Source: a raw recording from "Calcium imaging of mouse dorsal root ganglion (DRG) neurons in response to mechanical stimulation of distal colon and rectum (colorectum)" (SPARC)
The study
The authors image whole DRGs kept alive ex vivo and still connected to the colorectum, to map which sensory neurons respond to mechanical and chemical stimulation of the gut. Only a small share of a ganglion's neurons serve the colon.

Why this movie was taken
It is one of many raw recordings across ganglia, mice and stimuli, not chosen for what it shows. Here, the L6 ganglion of a female, 20.1 weeks, zymosan group (not explained in the record). VGLUT2 sensory neurons express GCaMP6f, brighter when calcium rises. The file name suggests graded distension, 15 to 60 mmHg; onset times are not recorded. "Lyr2" is unexplained, perhaps a focal layer. Widefield, 175 frames over about 35 s (estimated), one kept in 12, so brief events can be missed; scale unknown. Top: fluorescence as deposited, reduced. Bottom: same field, aligned, each spot's rise over baseline relative to its surroundings (black none, white 4%), lightly smoothed. It hides whole-field changes; movement, focus shifts or debris can light it up, and rings or crescents are probably dust.

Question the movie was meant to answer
Do any neurons in this ganglion change calcium during the stimulus, and if so which, where and when?

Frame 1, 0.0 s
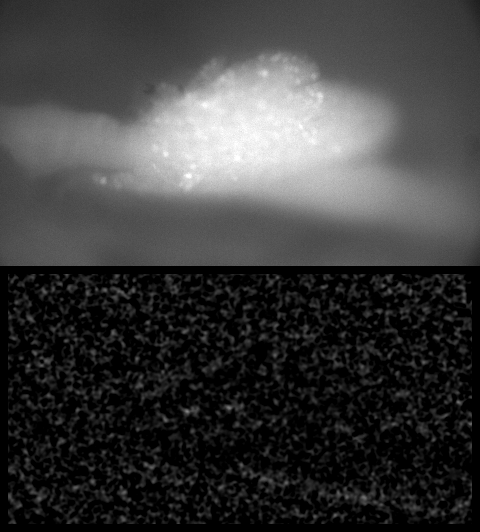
The L6 dorsal root ganglion is a cluster of sensory cell bodies, each sending one axon branch out to the periphery and another into the spinal cord. Here it forms the swollen, speckled body between paler nerve or root trunks. In colorectal afferents, distension is known to stretch the endings in the gut wall and open mechanically gated channels; if this drives spikes, they travel up the axon and can invade the soma, where voltage-gated channels admit calcium and GCaMP6f brightens. Thresholds differ between afferents, so graded pressure could recruit different cells, but few L6 neurons serve the colon, so most should stay silent.

At this moment the ganglion looks at rest. Individual somata stand out mainly along its edges, while deeper or out-of-focus cells merge into a central glow. That brightness probably reflects differences in GCaMP6f expression, resting calcium and depth, so a bright neuron is not necessarily an active one. The rise map is mostly noise, with two slightly stronger patches over the middle of the ganglion, too weak to call responses; slight tissue movement could produce them. Whether the gut is already under pressure is unknown, so this is a reference for later frames rather than a proven pre-stimulus baseline.

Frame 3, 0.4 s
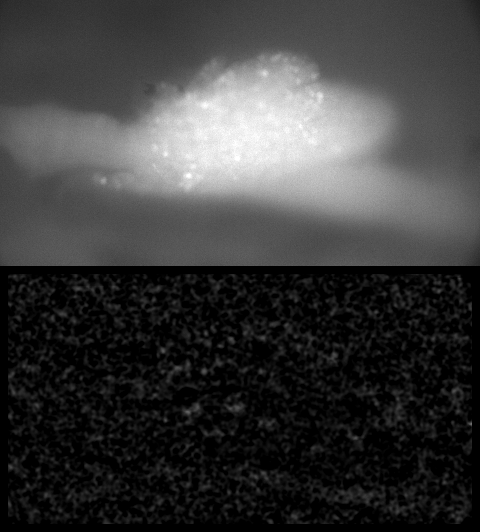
No neuron shows a convincing calcium response over this interval, so either no spike train has reached the somata in view or the calcium it admitted is too small to detect here. The somata along the ganglion's edges keep their brightness.

The two weak patches over the middle of the ganglion stay in the same places, so they are less likely to be random noise than the first note implied. They still do not brighten progressively, as a soma would if repeated spikes kept adding calcium faster than pumps removed it. The patch nearer the narrow trunk lies beside a dark arc, which suits a small tissue shift or dust better than a firing cell, although the tail of an earlier transient cannot be excluded. A faint streak along the lower trunk weakens. Because it follows the trunk rather than a cell body, it is probably movement or uneven light rather than axonal calcium.

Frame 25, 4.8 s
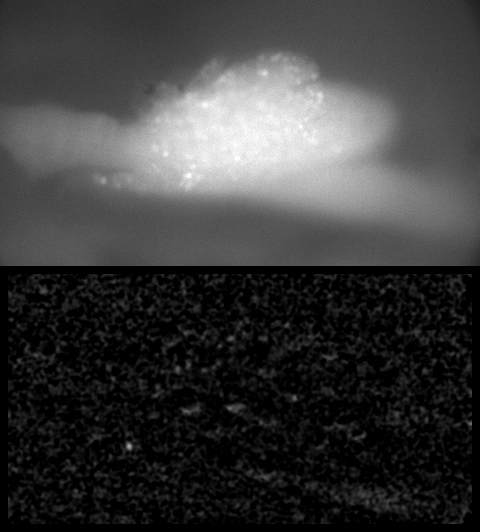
One neuron now appears to be responding: a soma in the short row of cells on the ganglion's lower edge, beside the narrow trunk, has raised its calcium twice. It is silent at 2.6 s, reaches nearly 2% by 3.6–3.8 s, sinks to about 1% near 4.4 s and climbs again to 2.4% now. The signal is compact, soma-sized and lacks a dark partner, while neighbouring somata stay flat, so tissue movement is an unlikely cause. Two separate small peaks fit a few scattered spikes better than a steady train. In this kind of preparation a single spike can lift a DRG soma's GCaMP6f by about 3%, and the signal usually recovers within 1–2 s (PMC6513768), so each peak could be one or a few spikes.

The ganglion itself has not moved, so there is no sign yet that the gut is being distended. Spontaneous firing is therefore the simpler reading, although a stimulus that leaves the ganglion still cannot be excluded.

A fainter spot near the cells on the opposite side of the ganglion flickers without building, so it is not yet a response. The two central patches persist as crescents without growing, which favours dust or a small shift over firing.

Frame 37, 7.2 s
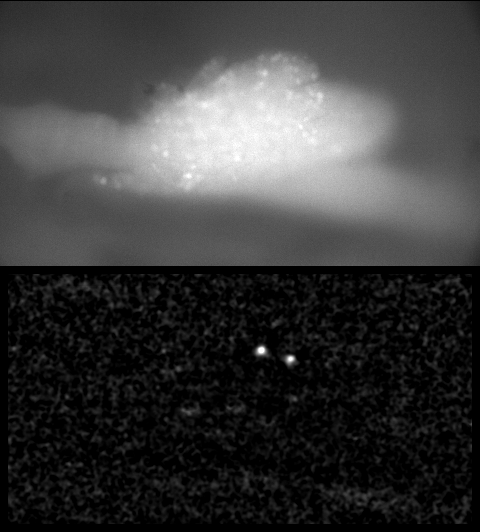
Two neurons in the upper lobe of the ganglion, opposite the earlier responder, have switched from quiet to strongly active, probably because the gut wall has just been stretched. Both somata are flat at 6.0 s, raised at 6.4 s and bright by 6.8 s, and they stay high now, near or above the top of the 4% scale. They emerge in the raw fluorescence too, where no distinct cell stood before, and nearby bright somata stay flat, so dim resting cells can be strong responders. Such a fast rise that holds probably reflects spike bursts loading each soma with calcium faster than it is cleared.

At 6.4 s the whole ganglion also makes its first shift, very small but abrupt and then held. A distension step tugging the attached nerve would explain both the shift and the near-simultaneous onset in two cells that do not touch. The movie carries no pressure trace, so this remains an inference, but it is more direct than coupling through satellite glia. If this is the lowest pressure, both afferents have low thresholds.

The lower-edge neuron faded after 4.8 s but kept a weak signal until about 7 s. Its activity began well before the shift, so it was separate from this response. The central patches remain unchanged.

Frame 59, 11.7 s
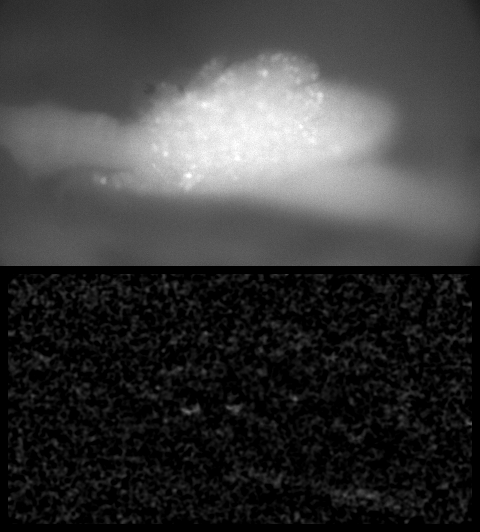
Both upper-lobe neurons have now unloaded most of their calcium, but along different courses that suggest different adaptation to the same held stretch. The ganglion's small shift lasted from 6.4 to about 10.7 s and then reversed abruptly. The neuron toward the broad trunk was already fading while the shift was held: high at 8.0 s, about half by 9.0 s and near baseline by 10.3 s. Its neighbour nearer the ganglion's centre declined from 8.0 s to a steady level of about 2.6% that lasted until 11.1 s, then fell quickly and is only faintly raised now.

If the shift marks a pressure step, the trunk-side afferent adapts quickly, whereas the central one keeps firing at a lower rate until the stretch ends. The fall begins a few tenths of a second after release, and GCaMP6f in DRG somata usually recovers within 1–2 s (PMC6513768), so it fits loss of drive followed by ordinary clearance. Slow release from internal stores is not needed to explain the plateau, though it is not excluded.

A third soma, near the lobe's outer edge, rose weakly, to about 1.5%, between 7.4 and 9.3 s. It is compact and separate from the bright pair, so a deeper or defocused neuron may have joined briefly. A faint spot just beyond the trunk-side neuron also appears from about 10.7 s. The central crescents persist unchanged.

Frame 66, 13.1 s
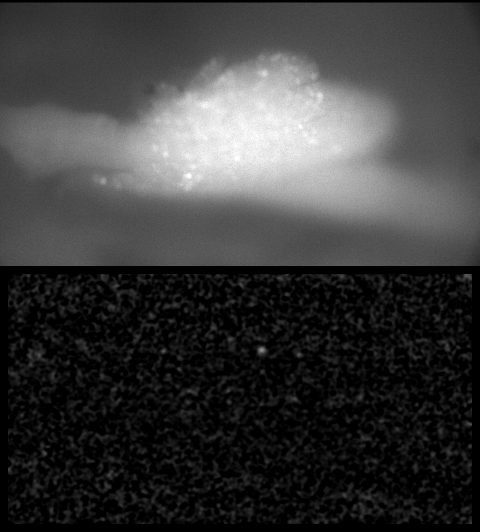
The upper-lobe neuron nearer the ganglion's centre is starting to fire again, as the ganglion makes a second shift. Its soma had dropped to its lowest level by 12.3 s, begins to rise at 12.9 s and stands at about 2% now, in the same place as in the first response. The bright somata near it stay flat. The trunk-side partner is still at baseline, so it has not yet been recruited.

The whole ganglion moves in the same direction as before from 12.7 s, and already further than the first time. The central crescents fade from 12.7 s and are lost by 13.1 s, as expected if tissue slides relative to fixed dust, which strengthens the view that they were never neurons. A larger second pressure step that stretches the colorectum and tugs the attached nerve would explain the shift, and the calcium rise about 0.2 s behind it. Without a pressure trace this is an inference, but pairing a shift with recruitment for the second time makes coincidence less likely.

A faint spot about one soma's width beyond the trunk-side neuron persists from about 10.7 s without building. It lies in a slightly different place from that neuron, so it is probably another, weakly active cell.

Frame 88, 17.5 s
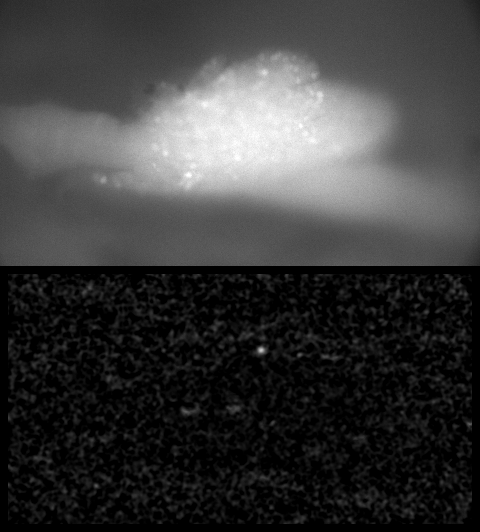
The same two upper-lobe neurons that fired in the first round have responded again, and their different adaptation repeats. Calcium in the central soma climbed to the top of the scale by 13.7 s, dipped to about 2.8% at 14.9 s, rose again to 3.5% near 15.3 s and then held at about 2.5–3%. Its partner toward the broad trunk followed about 0.4 s later, peaked near 3% at 13.9–14.1 s and fell to about 1% by 14.7 s, with only a weak signal afterwards.

The ganglion stayed displaced from about 12.7 to 17.1 s, further than in the first round, and then swung back. The response therefore again fits a held distension step: the trunk-side afferent signals mainly its onset, while the central one keeps firing throughout. The second hump shows calcium being reloaded, so slow clearance alone cannot explain the long plateau.

The trunk-side peak is smaller than before although the shift is larger, so its somatic calcium does not simply follow stretch. Partial adaptation or desensitisation could explain that.

The central crescents changed their curvature during the displacement and returned to their earlier form when it ended at 17.3–17.5 s, while the active soma stayed put, so tissue movement explains them but not the neuron. The lower-edge neuron stayed silent.

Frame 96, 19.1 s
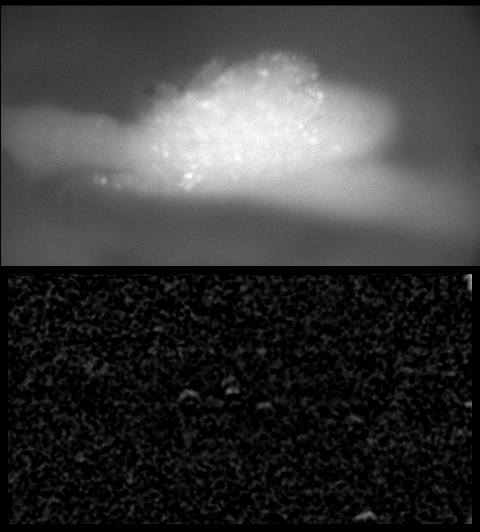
The central upper-lobe neuron has switched off after the second stretch ended, and is beginning to fire again as a third begins. Its soma is still near 2.8% at 17.5 s, then falls steadily from 17.7 s and is at baseline by about 18.7 s. The fall starts a few tenths of a second after the ganglion swings back at 17.3–17.5 s and takes little more than a second, the usual recovery time of GCaMP6f in DRG somata (PMC6513768). The long plateau therefore probably needed continued firing, which stopped when the gut wall was released.

The ganglion then moves again, abruptly, at 18.9–19.1 s and further than in either earlier round. The central crescents disappear at 18.9 s and return displaced, arching the other way, at 19.1 s, as expected if tissue slides past fixed dust. The brief streak along the narrow trunk's edge probably reflects the same motion, not axonal calcium.

By 19.1 s the central soma is back at about 1%. One weak frame could be noise, but its place and its timing suggest the start of a third response, in line with a third and stronger distension step.

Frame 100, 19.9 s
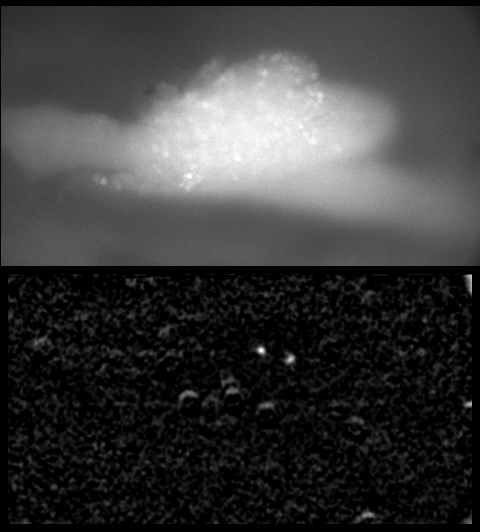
The same two upper-lobe neurons are recruited for a third time, just after the ganglion's third and larger shift. The soma nearer the ganglion's centre leads: it reaches 2.4% at 19.3 s and is bright from 19.5 s. The one toward the broad trunk follows, about 1% at 19.5 s and near 3% by 19.9 s. The crescents barely change once the shift is complete, so movement does not explain the continued climb.

The order suggests a shared drive that reaches the leading afferent's threshold first, though faster calcium loading in that cell could also produce the lag. The leader reloads within about half a second of reaching baseline, so adaptation or fatigue has not left it unresponsive.

Onsets near 6.4, 12.9 and 19.1 s are almost evenly spaced, and each comes within a few tenths of a second of a shift that is larger than the one before and then held. This pattern is what successive distension steps of rising pressure should produce, and it argues against independent spontaneous firing. In published recordings from this type of preparation, distension was given as four 5-second steps from 15 to 60 mmHg (PMC6513768). Recruitment has not visibly widened at the third step.

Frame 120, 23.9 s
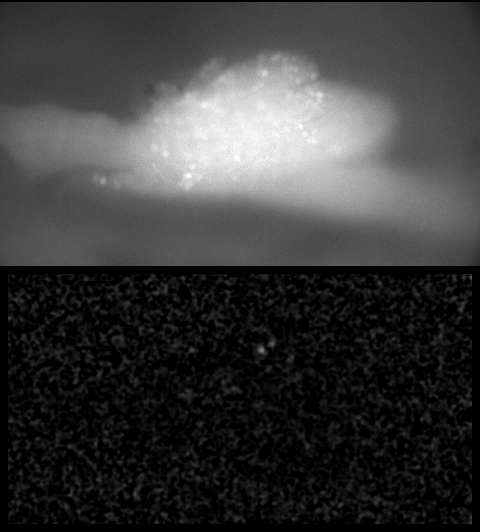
The same pair of upper-lobe neurons held their calcium high during the third stretch, then unloaded one after the other. The soma toward the broad trunk stays bright through 21.3 s, is down to 1.7% by 21.9 s and gone by about 22.7 s. The one nearer the ganglion's centre remains above 3% through 22.5 s, then falls to about 1.2% by 23.3 s. The order repeats the earlier rounds, suggesting a stable difference between the cells: the central one probably adapts more slowly. This time, however, its fall begins before the ganglion swings back, so it too adapts when the stretch is stronger or repeated.

The ganglion returns most of the way at 23.7–24.1 s, which probably marks release of the third pressure step. At about the same time the central soma rebounds slightly, to 1.8%, and a fainter spot appears beside it, toward the lobe's outer edge, that could be another cell. The crescents vanish at this moment, so movement might contribute. If the rise is real, it is better read as activity around release, when the gut wall recoils and fluid leaves the lumen, than as a response to a new stretch.

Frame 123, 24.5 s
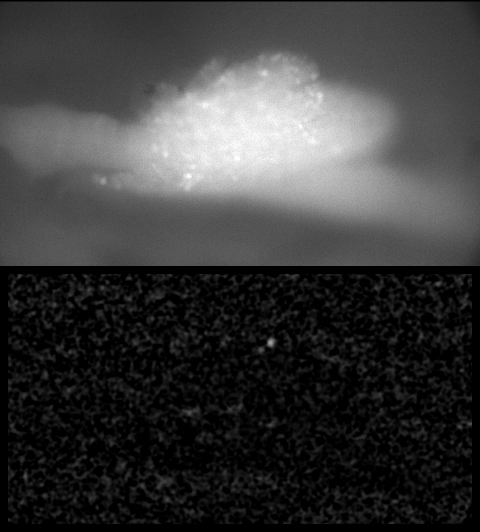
A second soma in the upper lobe is now loading with calcium as its close neighbour unloads, so the activity around the third release has passed to a new cell. The neuron nearer the ganglion's centre is modestly raised at 23.9 s and declines to about 1.2% by 24.5 s. The spot beside it, toward the lobe's outer edge, strengthens from about 1% at 23.9 s through 24.1 and 24.3 s and is now the brightest response, at 2.3%.

Both spots keep fixed positions and overlap in time, so one displaced cell is unlikely. The ganglion finished swinging back by about 24.1 s and the crescents then barely change while the outer soma keeps brightening, which argues against movement.

It is probably a third upper-lobe neuron, silent during all three held stretches and recruited only around the third release. It could sense recoil of the wall, a change in luminal flow, or a slower after-effect of strong stretch; spontaneous firing is also possible. The opposite trends make simple calcium spread through satellite glia less likely, though blur between neighbours limits this reading.

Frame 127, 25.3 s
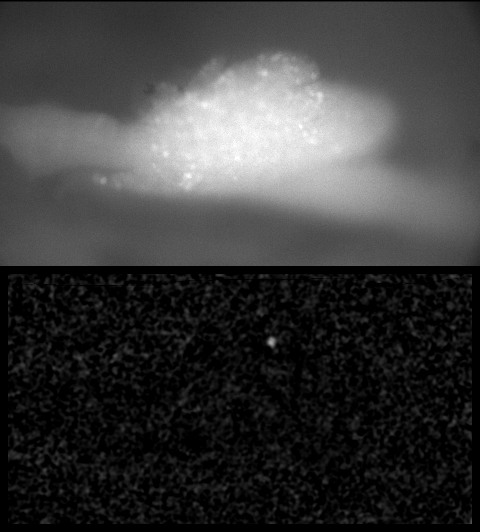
The third upper-lobe neuron is holding its calcium up while its neighbour falls silent, so the handover is complete. The outer soma stays at about 2.4–2.6% from 24.5 to 25.3 s with no clear further climb, whereas the central soma drops from about 0.8% at 24.7 s into the noise by 25.1–25.3 s. A plateau of most of a second suggests that firing continues at a rate where calcium entry roughly matches removal, although slow clearance after a short burst could look similar over so brief a time. Its persistence without the neighbour strengthens the case for a separate cell.

The ganglion rests close to its original position throughout this interval, so the gut is probably at low pressure between steps. The outer neuron is therefore active without a held stretch, unlike the pair beside it, which have been active mainly during the displacements. The central crescents last through 25.1 s and vanish at 25.3 s, which may be the first sign of renewed tissue movement. The active soma barely changes, so movement does not explain its signal.

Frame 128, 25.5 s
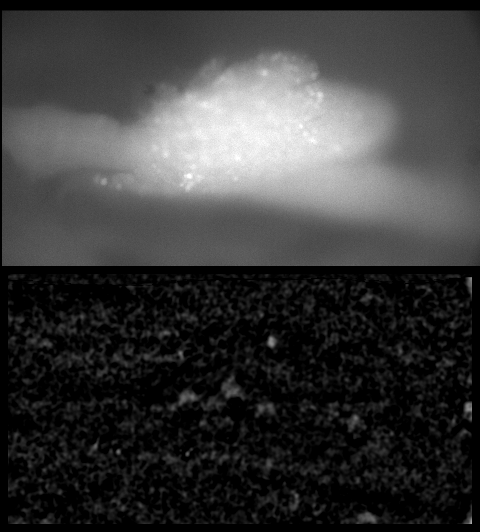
The third upper-lobe neuron stays active while the whole ganglion is suddenly displaced, probably by a fourth and strongest distension step. Its soma remains clearly raised at 25.5 s, slightly dimmer than at 25.3 s, and keeps its place within the aligned tissue, so the signal belongs to the cell. Its plateau has now lasted about a second, which still fits continued firing, though slow clearance remains possible.

The ganglion has jumped within about 0.2 s, in the same direction as the three earlier shifts and almost twice as far as the third. It comes about 6.5 s after that shift, close to the spacing between the earlier ones, so a programmed pressure step explains it better than handling or an irregular gut contraction.

Broad patches appear together over the ganglion's middle and outside the tissue, as expected if it slid past fixed dust and uneven light. Small spots also appear at somata along the lower edge, but cells there look sharper while some others blur, so a tilt or focus change explains them better than recruitment.

The central and trunk-side neurons, which answered each earlier shift within a few tenths of a second, are still silent at this moment.

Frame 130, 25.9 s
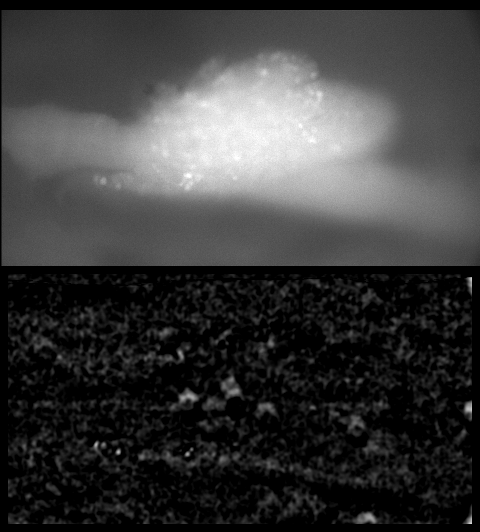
The central and trunk-side neurons of the upper lobe are beginning to respond to the fourth shift, while the outer neuron loses part of its signal. The central soma is silent at 25.5 s, about 0.5% at 25.7 s and 1.4% now; the trunk-side soma reaches about 0.8%. The displaced field is noisier, so each rise is weak on its own, but both lie in the places of the earlier responses and start within half a second of the jump, as before.

The outer soma falls from about 2.1% at 25.5 s to 1.6% at 25.9 s. Its firing may have slowed as the stretch began, but because the ganglion stays displaced and focus may have changed, some of the loss could be optical.

Several tight spots strengthen meanwhile among the lower-edge cells beside the narrow trunk, the row that held the first responder, and in the bright cluster next to it. They are smaller than the somata, appeared with the jump and sharpen together as the cells there change focus, so displacement explains them better than shared recruitment. The broad patches also persist, as expected if the tissue is being held in its new position.

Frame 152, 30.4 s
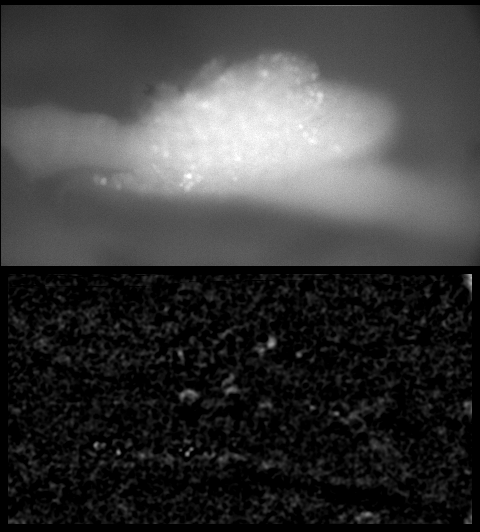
Both repeat responders of the upper lobe answer the fourth shift together, and then peak at different times. The trunk-side soma climbs from 25.9 s to nearly 3% at 26.6–27.6 s, halves by 28.2 s and is lost by about 29.0 s. The central soma rises alongside it to about 2% by 26.1 s, holds there, climbs again to 3.7% near 28.0–28.2 s and fades below 1% by 29.6 s. A shared start with separate endings matches the earlier rounds. This time the central cell fires hardest late in the hold and still fades before release, so its adaptation varies between steps. Neither response is larger than in earlier rounds despite the largest shift. Somatic calcium therefore does not grade with stretch here, though the scale saturated in the central cell before and focus has changed.

The ganglion stays displaced from 25.5 to about 30.2 s, then swings back. Around that release the central soma rebounds to 1.6% and the outer one strengthens from 1.7% to 2.2%, much as they did around the third release. A small soma just beyond the trunk-side neuron also rises, from about 29.2 s.

The broad patches and lower-edge spots fade with the return, which supports displacement there, while the upper-lobe signals persist.

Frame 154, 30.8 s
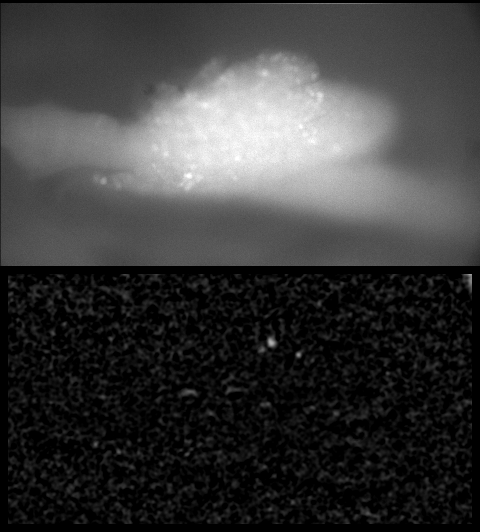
After the fourth release the outer neuron of the upper lobe is still active, and a small soma near the trunk-side responder has joined it. The outer cell's signal strengthens from 2.2% at 30.4 s to 2.6% at 30.8 s, so calcium entry is at least keeping pace with removal, probably through continued firing. The newcomer rises from about 1.5 to 1.9%. It sits about one soma's width beyond the trunk-side neuron, which is itself at baseline, so it is a different cell. A weak spot occupied the same place between about 11 and 17 s. The soma nearer the ganglion's centre is weakly raised and starting to fade.

In the glowing middle of the ganglion, toward the lower edge, another soma is just emerging, at about 1%. Several cells are thus active just after the stretch has ended. They could respond to recoil of the gut wall or to fluid leaving the lumen, or be left excitable by the strongest step; chance overlap of spontaneous firing is also possible.

The lower-edge spots meanwhile sink almost into the noise and the crescents thin as the ganglion settles back toward its reference position. Their loss together further supports displacement there, while the upper-lobe signals outlast it, as real calcium should.

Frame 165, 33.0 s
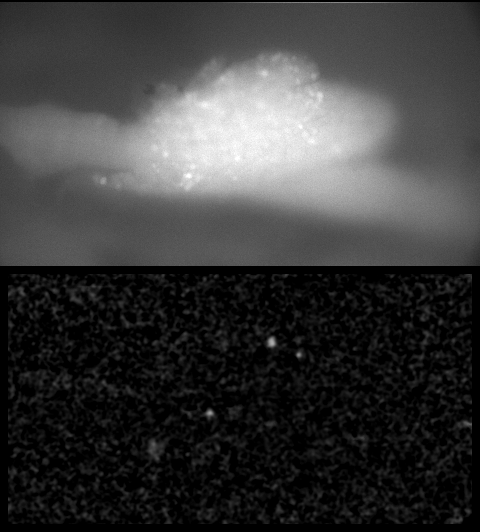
A neuron outside the upper lobe has now been recruited, just after the fourth stretch was released. Its soma lies in the glowing middle of the ganglion, toward the lower edge, where no single bright cell marks it beforehand, so high resting fluorescence is not needed to respond. It begins to rise at about 30.6–30.8 s, within half a second of the ganglion's return, is clear by 31.2 s, peaks near 3% at 32.0 s and is dimmer by 33.0 s. It was silent during all four held displacements. Loading over about a second followed by a slow decline suggests a spike burst that is now easing. The soma stays compact while the crescents fade, so movement is an unlikely cause.

The outer upper-lobe neuron holds its calcium near 2.5–2.9% throughout, favouring sustained firing, whereas the central one is lost by about 31.4 s. The small soma beyond the trunk-side neuron fluctuates between about 1.3 and 1.9%, so its firing may be uneven. Activity that outlasts the stretch in some cells, while the stretch-driven pair are silent, suggests a different trigger from held distension, such as release or luminal flow, though spontaneous firing remains possible.

A broader haze near the lower-edge cells emerges from about 32.4 s. It could be a deeper, blurred neuron, but movement is not excluded.

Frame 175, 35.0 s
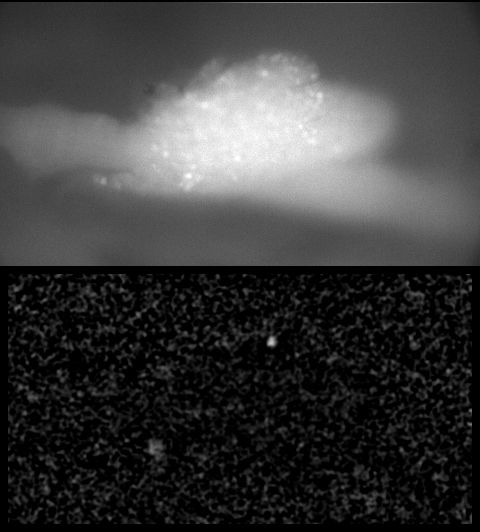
The recording ends with the active set shrinking, as two neurons lose calcium while one keeps it high. The mid-ganglion soma fades through 33.4 and 33.6 s to below 1% from 34.0 s, so its single response lasted a little over 3 s. The small soma beyond the trunk-side neuron stays near 1.8–2% to about 34.4 s, then weakens and is hard to separate from the higher noise at 35.0 s. The outer upper-lobe neuron creeps up to about 3% and stays bright, which favours sustained firing over slow clearance. The ganglion lies still near its original position, so this firing outlasts the stretch.

The haze at the lower edge strengthens to nearly 2% at about 34.2 s and then persists in place without returning crescents. A deeper, defocused neuron or small group now looks likelier than movement, but is unproven.

So a few neurons do respond. Two in the upper lobe fired with each of four held, growing displacements of the ganglion; an outer neighbour, a small soma nearby and a mid-ganglion cell were active mainly around or after release; and the lower-edge cell fired before any displacement. Most somata stay silent, as expected if few serve the colon. Distension is the likeliest drive for the repeating pair, whereas spontaneous firing remains possible for the others.

